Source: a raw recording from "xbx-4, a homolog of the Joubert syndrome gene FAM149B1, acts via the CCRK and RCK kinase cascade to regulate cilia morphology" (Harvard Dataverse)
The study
The authors filmed GFP-tagged XBX-4 in sensory cilia of live worms, in wild type and in mutants of dyf-18 (DYF-18 is the worm's CCRK kinase). The movies were made for kymographs and particle velocity measurements in amphid, phasmid and AWA cilia.

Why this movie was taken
It is one of many recordings in that collection, from the dyf-18 mutant, at the phasmid cilia in the tail. All recordings were deposited, whether used or set aside, so neither movement nor its absence should be assumed. Grey is GFP::XBX-4, expressed from the xbx-4 promoter (promoter and tag order inferred from the file name). Dendrites and tissue autofluorescence may also appear. Single optical plane, one channel (488 nm), full field 512 x 512 px, 0.133 µm per pixel (about 68 µm across). 363 frames, 0.301 s apart, 0 to 108.9 s. No stimulus is recorded; age, immobilisation and body orientation are unknown. Light smoothing, fixed contrast with gamma 0.5 (brightest spots may clip), no bleach, drift or focus correction here; brightness cannot be compared between movies.

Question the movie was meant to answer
How is GFP::XBX-4 distributed in dyf-18 mutant phasmid cilia, and does any of the signal move along them over time; if so, in which direction and how fast?

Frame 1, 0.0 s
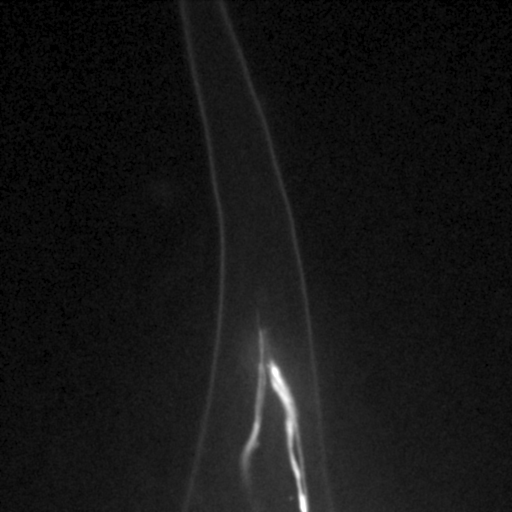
The two phasmids, paired sense organs in the worm's tail, each send the PHA and PHB dendrites toward a small cuticular opening, where each ends in a cilium, normally about 8 µm long (PMC11043347). In normal worm cilia, kinesin-II and OSM-3 carry IFT trains from the base toward the tip, and dynein-2 returns them, at roughly 0.7 to 1.4 µm/s (PMC3112216). DYF-18 potentiates DYF-5 to limit ciliary length, its loss lengthens cilia in other studies, and XBX-4 regulates DYF-18 in several sensory neurons (PMC9391949). The movie tests where GFP::XBX-4 sits without that kinase, and whether any of it travels.

XBX-4 fills both phasmid bundles continuously, which converge toward the narrowing tail tip between faint cuticle edges. The brighter bundle resolves into at least two strands proximally, probably PHA and PHB. It is brightest at two places, near its distal end and in a short proximal stretch at the field edge, but both saturate, so they cannot be ranked; XBX-4 may accumulate distally, although overlapping strands would also brighten it. The dimmer bundle steps down to a thin strand with a still fainter trace beyond, and its proximal end leaves focus. The brighter bundle's visible run is about 20 µm, so it is either an abnormally long cilium or includes dendrite. The proximal bright stretch could be a ciliary base, but that is a guess. One frame cannot show transport.

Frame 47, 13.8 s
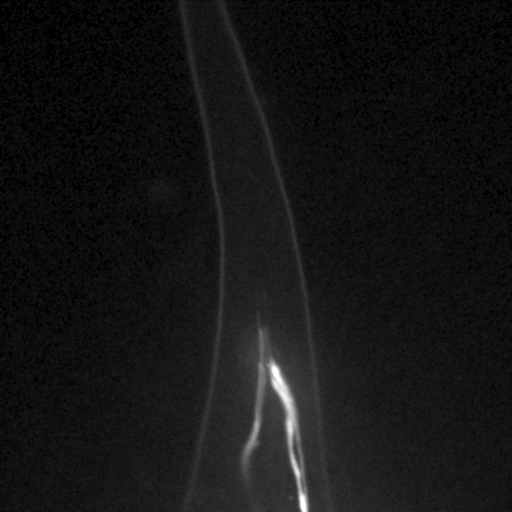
The phasmid cilia hold their XBX-4 in an almost unchanged pattern for 14 s: both bundles keep their shape, the brighter one keeps its bright distal pool, and no bright patch is seen to advance or retreat. Followed frame by frame, neither bundle shows a moving streak, so repeated trains carrying more than about 5% of the local signal in the stronger bundle, or 10% in the dimmer one, are unlikely. Weaker trains could still pass, and a steady flow through a filled cilium would leave its average signal unchanged.

The main difference is distal, where the faint second strand beside the dimmer bundle's thin end becomes easier to see. It was already there at the start: its own signal is nearly constant while its neighbour loses about a tenth, so it has not grown or newly filled with XBX-4. It could be a second cilium of that pair, or a weakly labelled extension of the brighter bundle, whose abrupt end would then not be its true tip. A slow focus change, perhaps with bleaching, probably explains the altered balance.

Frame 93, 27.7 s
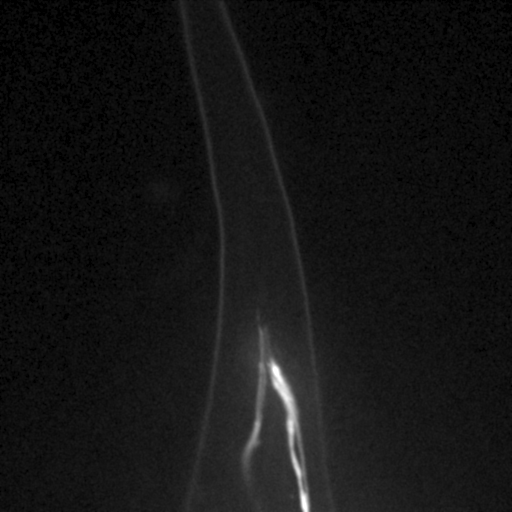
The phasmid cilia keep their XBX-4 in place for another 14 s. The bright patch at the end of the stronger bundle neither spreads nor shifts along it, so this pool is either stably held or constantly renewed by balanced traffic. No separate particle can be followed, but small or fast IFT trains could be hidden in such filled cilia.

The faint second distal strand persists and now seems to run back to the stronger bundle's bright end. This favours a weakly labelled extension of that bundle, though overlap with a neighbouring cilium remains possible. Both bundles therefore appear to drop in XBX-4 at about the same level, with roughly 4 to 5 µm of dim strand beyond. That fixed step could mark the change from doublet to singlet microtubules, or simply where one cilium of each pair ends.

The slight sideways shift of the proximal bundles follows the cuticle, so it is body movement, not transport.

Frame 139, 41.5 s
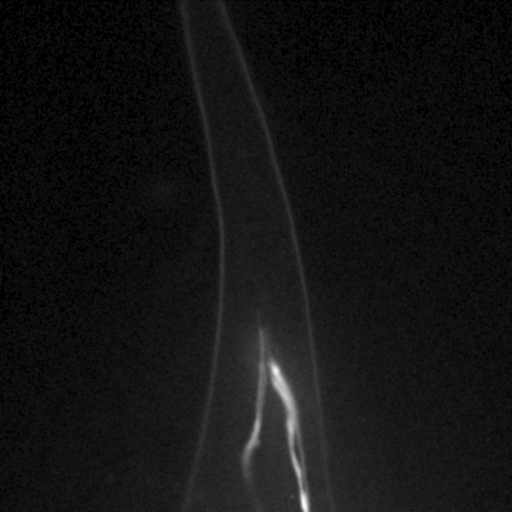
The phasmid cilia still show no convincing directed movement of XBX-4. What changes is their depth relative to the focal plane, and it changes abruptly: at about 34.0 to 34.3 s the stronger bundle softens and loses about a fifth of its signal, and its two proximal strands become harder to separate, while the dimmer bundle's proximal bend brightens by about as much. The dimmer bundle's middle stretch hardly changes, and nothing shifts sideways. A sudden refocus or a small jump of the worm in depth fits, with the bundles lying on opposite sides of the focal plane; the movie does not show which. Bleaching or XBX-4 leaving the cilium would be neither so abrupt nor able to brighten the other bundle.

The faint second distal strand loses about a fifth at the same moment, like the stronger bundle, whereas its neighbour barely dims. The strand and the stronger bundle therefore probably lie at a similar depth, modestly supporting the idea that the strand extends that bundle, and its fading need not mean XBX-4 has left it.

The stronger bundle's distal pool persists despite the blur. The proximal stretch at the field edge is about equally bright, so the pool is not the only concentration of XBX-4, and whether it is held or continually exchanged remains open.

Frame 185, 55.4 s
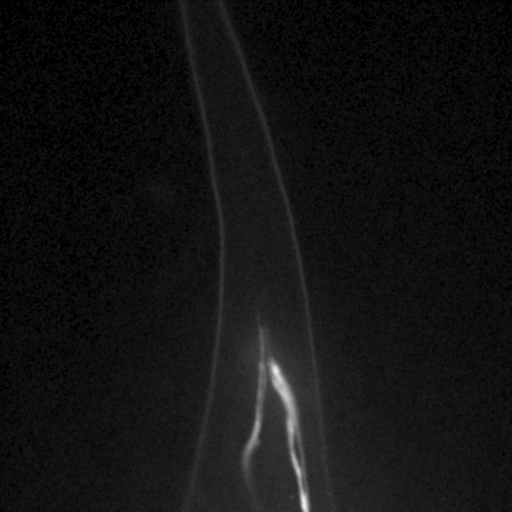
The phasmid cilia hold their XBX-4 in place for a further 14 s. The stronger bundle's distal pool and the small bulge on the dimmer bundle's proximal bend both stay where they were, so the bulge is a fixed feature, perhaps a local swelling or a crossing strand, rather than a travelling IFT train. The worm has also stopped shifting, which makes this a cleaner stretch for detecting movement. Frame by frame none is visible, slow or at IFT speed; only trains carrying less than about 5 to 10% of the local signal would be missed.

The dimmer bundle's drop in XBX-4 now looks slightly more abrupt, with a blunt edge level with the end of the stronger bundle and a thin strand continuing beyond. Such an edge fits one cilium of the pair ending while its partner runs on, somewhat better than a gradual thinning of both, but a doublet-to-singlet transition remains possible. Because the step itself has not moved, a small focus change probably sharpened it, and the distal strand's few percent of fading is no more than bleaching could cause.

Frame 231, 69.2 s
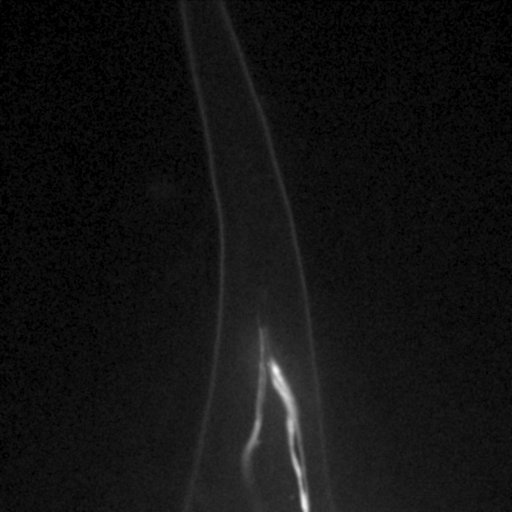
The phasmid cilia still hold XBX-4 in a stationary pattern: the distal pool, the drop in the dimmer bundle and the bulge on its bend all stay where they were, and no patch is seen advancing or retreating in any frame between. Trains too weak to stand out from the filled cilia remain possible.

The tail has instead drifted slowly back through focus, partly undoing the change at 34 s. The stronger bundle sharpens while the dimmer bundle's proximal bend fades by about a fifth, and the faint second distal strand recovers slightly with the stronger bundle. That joint return supports the two lying at one depth, and suggests that much of the strand's earlier fading was loss of focus rather than loss of XBX-4.

The stronger bundle now separates into parallel strands within its distal stretch. Side-by-side cilia, probably PHA and PHB, may therefore account for some of its brightness, although a bright point still sits at its end, so local accumulation remains plausible. Beyond the two thin distal strands, which end at one level, a fainter trace runs about 3 µm farther toward the tail tip. It has been there since the start and could be a sparsely labelled ciliary tip, but it is too weak to assign.

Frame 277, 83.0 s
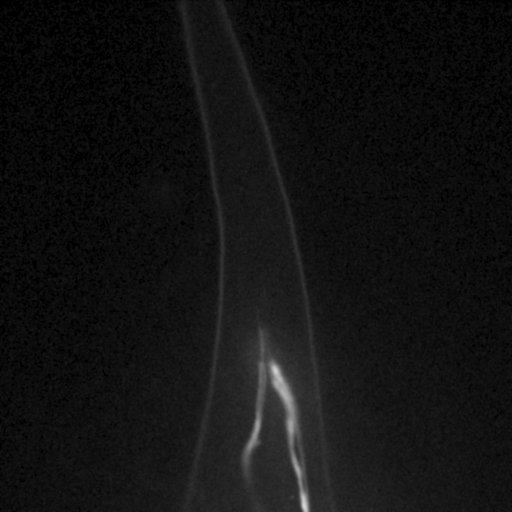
The phasmid cilia again keep their XBX-4 where it was, with the distal pool, the step in the dimmer bundle and the bulge on its bend all unmoved. No patch or faint streak is seen to travel from frame to frame.

The focal change of 34 s repeats in the same direction, again abruptly, at about 74.0 s. The stronger bundle softens and loses about 15% at once, its parallel strands merge and the faint second distal strand weakens, while the dimmer bundle's bend brightens by a similar fraction and its proximal run can be followed farther. Such a jump, without sideways movement and following a slow drift the other way, looks more like a focus correction than the worm moving, though a twitch in depth cannot be excluded. Neither bleaching nor XBX-4 moving between compartments would act within a third of a second.

The dimmer bundle's blunt edge is clearer again at the same level, so it is a fixed feature that focus reveals or hides. This makes the loss of XBX-4 from its distal strand less likely, and still fits one cilium ending beside a longer partner.

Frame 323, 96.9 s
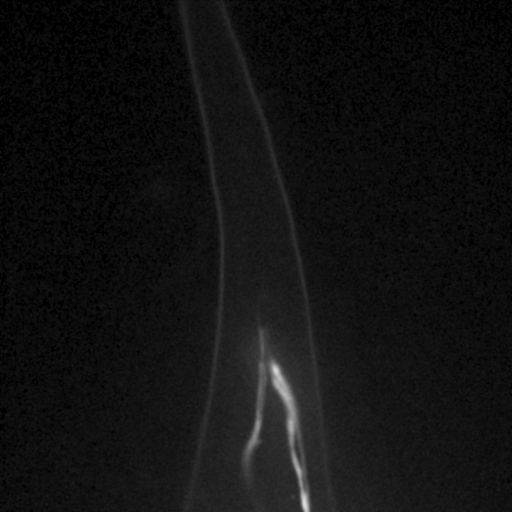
The phasmid cilia still hold XBX-4 in place: the distal pool, the step in the dimmer bundle and the bulge on its bend have not moved along the cilia, and no patch travels. The pool's edge stays within about 0.1 µm, so any bulk creep is below roughly 0.01 µm/s, far below IFT speed. Molecules could still exchange within the pool, and trains carrying only a few percent of the local signal could pass unseen.

The cilia drift gradually back toward the focus they had at 69 s. The stronger bundle's parallel strands separate again in both its proximal and distal stretches, and the faint second distal strand is a little clearer, while the dimmer bundle softens and its proximal run fades by about a fifth. This repeat of the opposite change favours focus over XBX-4 redistribution, although bleaching probably adds to the dimmer bundle's fading. It also strengthens the reading of the stronger bundle as side-by-side cilia, probably PHA and PHB.

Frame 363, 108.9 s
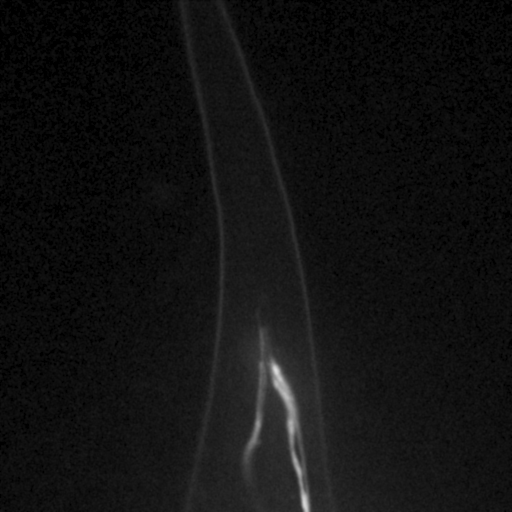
The phasmid cilia end the recording with XBX-4 where it began: the distal pool, the dimmer bundle's step and the bulge on its bend are all still in place, and no patch has travelled. The slight change of focus continues. The stronger bundle's parallel strands grow clearer, while the dimmer bundle's bend and bulge fade together by about a tenth. The dimmer bundle's distal strand keeps its width and loses only a few percent, so nothing suggests that XBX-4 is leaving it.

Because the pool and the step have kept their places within about 0.2 µm for 109 s, any bulk creep is below about 0.002 µm/s. This dyf-18 mutant therefore holds a stable XBX-4 distribution, by retention or by balanced exchange. Followed through every frame, neither bundle shows repeated directed movement at IFT speed; trains of roughly 5% of the local signal in the stronger bundle, or 10% in the dimmer one, should have appeared, whereas weaker ones remain possible. Without a marked ciliary base and matched wild-type measurements, the pattern cannot be attributed to losing DYF-18, nor ciliary length measured.

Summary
The phasmid neurons PHA and PHB end in cilia, which in other worm studies are built and maintained by kinesin-driven IFT toward the tip and dynein-2 return. In this dyf-18 mutant, XBX-4 fills two bundles continuously and keeps essentially one distribution from 0 to 108.9 s. The stronger bundle holds a bright pool near its distal end and a similarly bright stretch at the proximal field edge. The dimmer bundle drops, level with the pool's end, to a thin strand. A bulge on its proximal bend also stays put.

The main changes are in focus: two abrupt steps in the same direction, at about 34 and 74 s, each complete within two or three frames and without sideways movement, with slow drift back between and after them. They look like focus corrections, though the movie does not record the cause. At each step the stronger bundle dims by about a fifth while the dimmer bundle's bend brightens, which argues against XBX-4 redistribution. Under all this the signal fades: at matching sharpness the stronger bundle loses about 40% between 28 and 109 s, and the surrounding haze also fades, so bleaching probably contributes strongly. Stable retention and balanced exchange both fit.

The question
XBX-4 extends along both bundles, with a bright pool near the distal end of the stronger one, and weakly in about 4.5 µm of paired strand beyond the step, then about 3 µm of a single fainter trace. These landmarks stay within about 0.2 µm, so bulk creep is below about 0.002 µm/s.

Followed through all 363 frames, no repeated directed transport is visible in either bundle, so no direction or speed can be given. Trains arriving every couple of seconds should have shown if each carried about 5% of the local signal in the stronger bundle, or 10% in the dimmer one. Weaker traffic in these filled cilia is not excluded. Two other dyf-18 recordings show a similar bright end with thin strands converging beyond it. However, a bright stretch narrowing to a thinner distal one also occurs in a wild-type recording, so the step cannot be credited to losing DYF-18. Without a base marker, ciliary length cannot be judged.

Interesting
1. Both bundles drop in XBX-4 at nearly the same level, with thin strands beyond. This could mark a doublet-to-singlet transition, one cilium of each pair ending, or a ciliary base with dendrite behind it; the roughly 7 µm of thin structure beyond is close to a normal 8 µm phasmid cilium (PMC11043347). The step is certain, its meaning is not. Co-label the transition zone and axonemal tubulin, then use electron microscopy.

2. XBX-4 is concentrated near the stronger bundle's distal end. It may be trapped there or continually replaced, but parallel strands, clearest when that bundle is in focus, may add their signals. I am confident of the bright region, moderately of true accumulation. Photobleach it and measure recovery, with a membrane or tubulin marker to correct for volume.

3. The bulge on the dimmer bundle's bend lasts throughout. It could be a local swelling, a stalled deposit or a crossing strand. Its persistence is clear, its identity a guess. Z-stacks with IFT and membrane markers, in wild type and dyf-18, would separate these.

